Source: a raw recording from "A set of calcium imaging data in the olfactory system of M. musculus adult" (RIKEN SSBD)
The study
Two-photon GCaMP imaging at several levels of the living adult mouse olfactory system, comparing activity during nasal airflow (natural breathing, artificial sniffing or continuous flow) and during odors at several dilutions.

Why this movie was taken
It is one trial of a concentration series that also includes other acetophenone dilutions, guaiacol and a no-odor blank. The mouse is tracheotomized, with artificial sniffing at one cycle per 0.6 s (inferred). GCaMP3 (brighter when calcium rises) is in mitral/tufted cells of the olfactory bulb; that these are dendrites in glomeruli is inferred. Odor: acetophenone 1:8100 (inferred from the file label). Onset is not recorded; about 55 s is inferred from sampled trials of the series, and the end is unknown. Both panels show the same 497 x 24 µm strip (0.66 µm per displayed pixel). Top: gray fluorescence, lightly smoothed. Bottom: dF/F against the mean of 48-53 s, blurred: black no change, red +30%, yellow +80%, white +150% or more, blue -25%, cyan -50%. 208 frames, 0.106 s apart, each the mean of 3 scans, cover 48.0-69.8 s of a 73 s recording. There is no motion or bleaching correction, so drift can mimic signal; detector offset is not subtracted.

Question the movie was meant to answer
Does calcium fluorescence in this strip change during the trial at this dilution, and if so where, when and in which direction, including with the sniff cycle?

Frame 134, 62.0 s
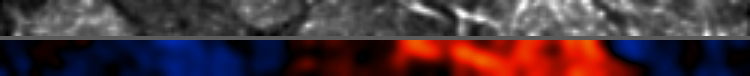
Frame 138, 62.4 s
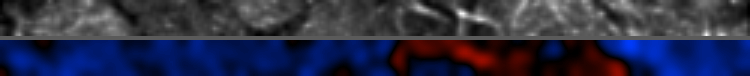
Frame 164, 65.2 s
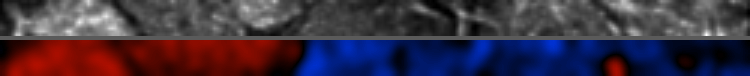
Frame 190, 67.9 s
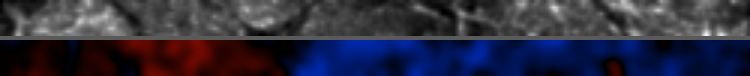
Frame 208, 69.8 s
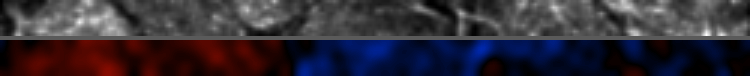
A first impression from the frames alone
After the odor, the sign of the calcium change follows which side of one border a territory is on, not its response to the odor. Seen: after about 63.5 s every territory on the first-bright-glomerulus side is at or above baseline, and nearly everything beyond the border, including the far end, is at or below it. Two territories break a simple inversion. The dim territory was hardly suppressed during odor but rises to about +13 to +17%. The far end was suppressed to about -20% but does not rebound. Rebound from inhibition plus adaptation of driven inputs would not predict this. Inference: a regional gain change, such as short-axon or centrifugal modulation with a domain edge here, could set the aftereffect. A slow focus tilt is the main rival, though the edge is sharp and anatomical.

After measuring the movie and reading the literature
Border splits after-effects for one odor only
After acetophenone, calcium in a strip of mouse olfactory bulb stays above its starting level on one side of a border and below it on the other, but after guaiacol 3 of 7 territories break that pattern, so the border does not by itself set the sign, and what does set it is not settled.

The first reader saw that after acetophenone every territory on one side of a border sits above its starting calcium level and nearly everything beyond it sits below. That is correct. In this movie 7 of 7 territories fit: the three left ones are +4 to +10%, the four right ones -5 to -13%, against a baseline scatter of about 2% or less per sniff-length block. The step is about 17 µm wide. Both other acetophenone trials repeat it, 21 of 21 territory-trials in all. Blurring, frame averaging and choice of baseline or window do not produce it.

The inference was that position sets the sign. Acetophenone cannot test this well, because the suppressed glomeruli G1 and small lie left and all driven patches lie right. Guaiacol separates them, and there side fits only 4 of 7. G1 and small, now excited, end below baseline (-19% and -10%), and driven patch B ends above it (+8%). So side alone does not fix the sign. This rests on one guaiacol trial in one mouse, and an edge that acts only after some odors is not excluded.

The measurements do not establish simple inversion instead. It fits 19 of 24 territory-trials overall against 25 of 28 for side, and 4 of 6 within guaiacol, or 2 of 4 if the response is measured late in the odor. G1 and small had already crossed below baseline near 60 s, before the apparent end of the odor, so their deficit may be suppression that began during it. In the blank, both are suppressed without rebound. Neither rule predicts guaiacol when held out.

What is seen is that after-effects belong to territories and, in three of seven, change with the odor. Why is untested. Adaptation of sensory input, continuing inhibition, residual odor and cell properties all remain. Rebound of odor-inhibited juxtaglomerular neurons (PMC3578271) and adaptation of mitral/tufted glomerular responses (PMC4585128) are already published.

Focus tilt is unlikely for the split: lateral shift is at most 0.09 µm, and the pattern depends on odor. Driven patch A loses about 13% of its mean but about 60% of its sniff modulation, which simple dimming would not give. Axial movement cannot be excluded without a red marker, and texture does change more in odor trials than in the blank.

The reader was right about two territories. Dim rises after 4 of 4 odor trials and not in the one blank. The far end stays low after 4 of 4, but is already 4% low in the blank, so part may be drift. The dim rise is what is left to follow.

The source paper could not be read; the probable one, Iwata et al. 2017, is an inference, and its Figure 6 or S6 may plot these traces.

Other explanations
1. Regional gain change with a fixed domain edge (the reader's inference). For: 21 of 21 acetophenone territory-trials, within-trial R2 0.75-0.85. Against: 3 of 7 fail after guaiacol (G1, small, B), with dim still positive between the two reversed territories; the blank shows no split. About 10%, since one trial decides it. An edge that acts only after some odors is not excluded, about 10%.

2. Slow focus change. For: no red marker; texture correlation drops more in odor trials than in the blank (to 0.90 in A at 1:900, and 0.955-0.97 in dim), though activity itself changes texture. Against: lateral shift at most 0.09 µm, sharp fixed step, pattern depends on odor. About 5% for the split; higher for dim.

3. Blood-volume absorption dimming driven territories. Simple attenuation would cut mean and sniff modulation equally, but A loses about 13% of the mean and about 60% of the modulation (0.070 to 0.027). Background fluorescence and undeducted offset would weaken this test. Under 5% as main cause.

4. Bleaching or drift. Rises occur and blank shifts are -0.04 to +0.03. R is -0.040 in the blank, so half or more of R's deficit could be this, or an after-effect of its +0.051 rise there.

5. Residual odor or continuing odor-period inhibition. Fits B after guaiacol and the early fall of G1 and small; stimulus end is not recorded, so not testable here.

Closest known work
Nearest opened: PMC3578271 (passages read), mouse juxtaglomerular neurons in vivo. Cells inhibited by odor resume firing at offset, and 4 of 7 rebound above the prestimulus rate; 3% of cells and 2% of glomerular regions show OFF responses. Same: rebound after odor inhibition. Differs: other cell types, no border, no lasting deficit in driven glomeruli.
- PMC4585128 (passages read): GCaMP2 mitral/tufted glomerular responses are reduced for minutes after 30 s of odor, attributed to sensory-neuron adaptation. Same: after-effect in driven glomeruli. Differs: measures the next odor response, not the level after offset.
- PMC8059884 (passages read): mitral/tufted suppression often comes with glutamate below baseline. Differs: no sided after-effect in the passages read.
- PMC8127944 (passages read): extends its response window by 1 s for rebound in tufted cells, citing another paper.
- PMC6397952 (passages read): some mitral/tufted cells respond to concentration decrements; single-sniff spikes.
- PMC13116878 (passages read): stable glomerulus-specific basal activity partly driven by airflow.
- PMC4219419 (opened): no match for offset or rebound.
- PMC4633092 (not in the open collection): not tested.
Left as new: at most the odor-unselective slow rise of the dim territory (4 of 4 odor trials, 0 of 1 blank), one strip.

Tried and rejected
- Fixed side rule: 21 of 21 in acetophenone, 4 of 7 in guaiacol; held-out R2 -1.02.
- Simple inversion: 19 of 24 overall, 4 of 6 in guaiacol or 2 of 4 with a late-odor window; held-out R2 -0.63. My first draft leaned on it too far.
- Odor-period mean as predictor within acetophenone: 42-56% of column variance. Column p values are not used because neighbouring columns are not independent.
- Each territory's mean of other trials: R2 0.57-0.73 in acetophenone, -0.80 in guaiacol.
- Choice of post-odor window (63.5-69.9, 63.5-65.5, 67.5-69.9 s): same counts. Choice of baseline window: no sign change.
- Lateral motion and duplicate trials: not supported. The dF/F-panel trial correlations of up to 0.82 in a check reflect shared sniff timing, an inference from the low grey residuals.
- Grey-panel mean ratios were not used as dF/F, because the display floor is unknown.
- Searches for long post-odor after-effects found no closer open paper; a check was refused, limit reached.

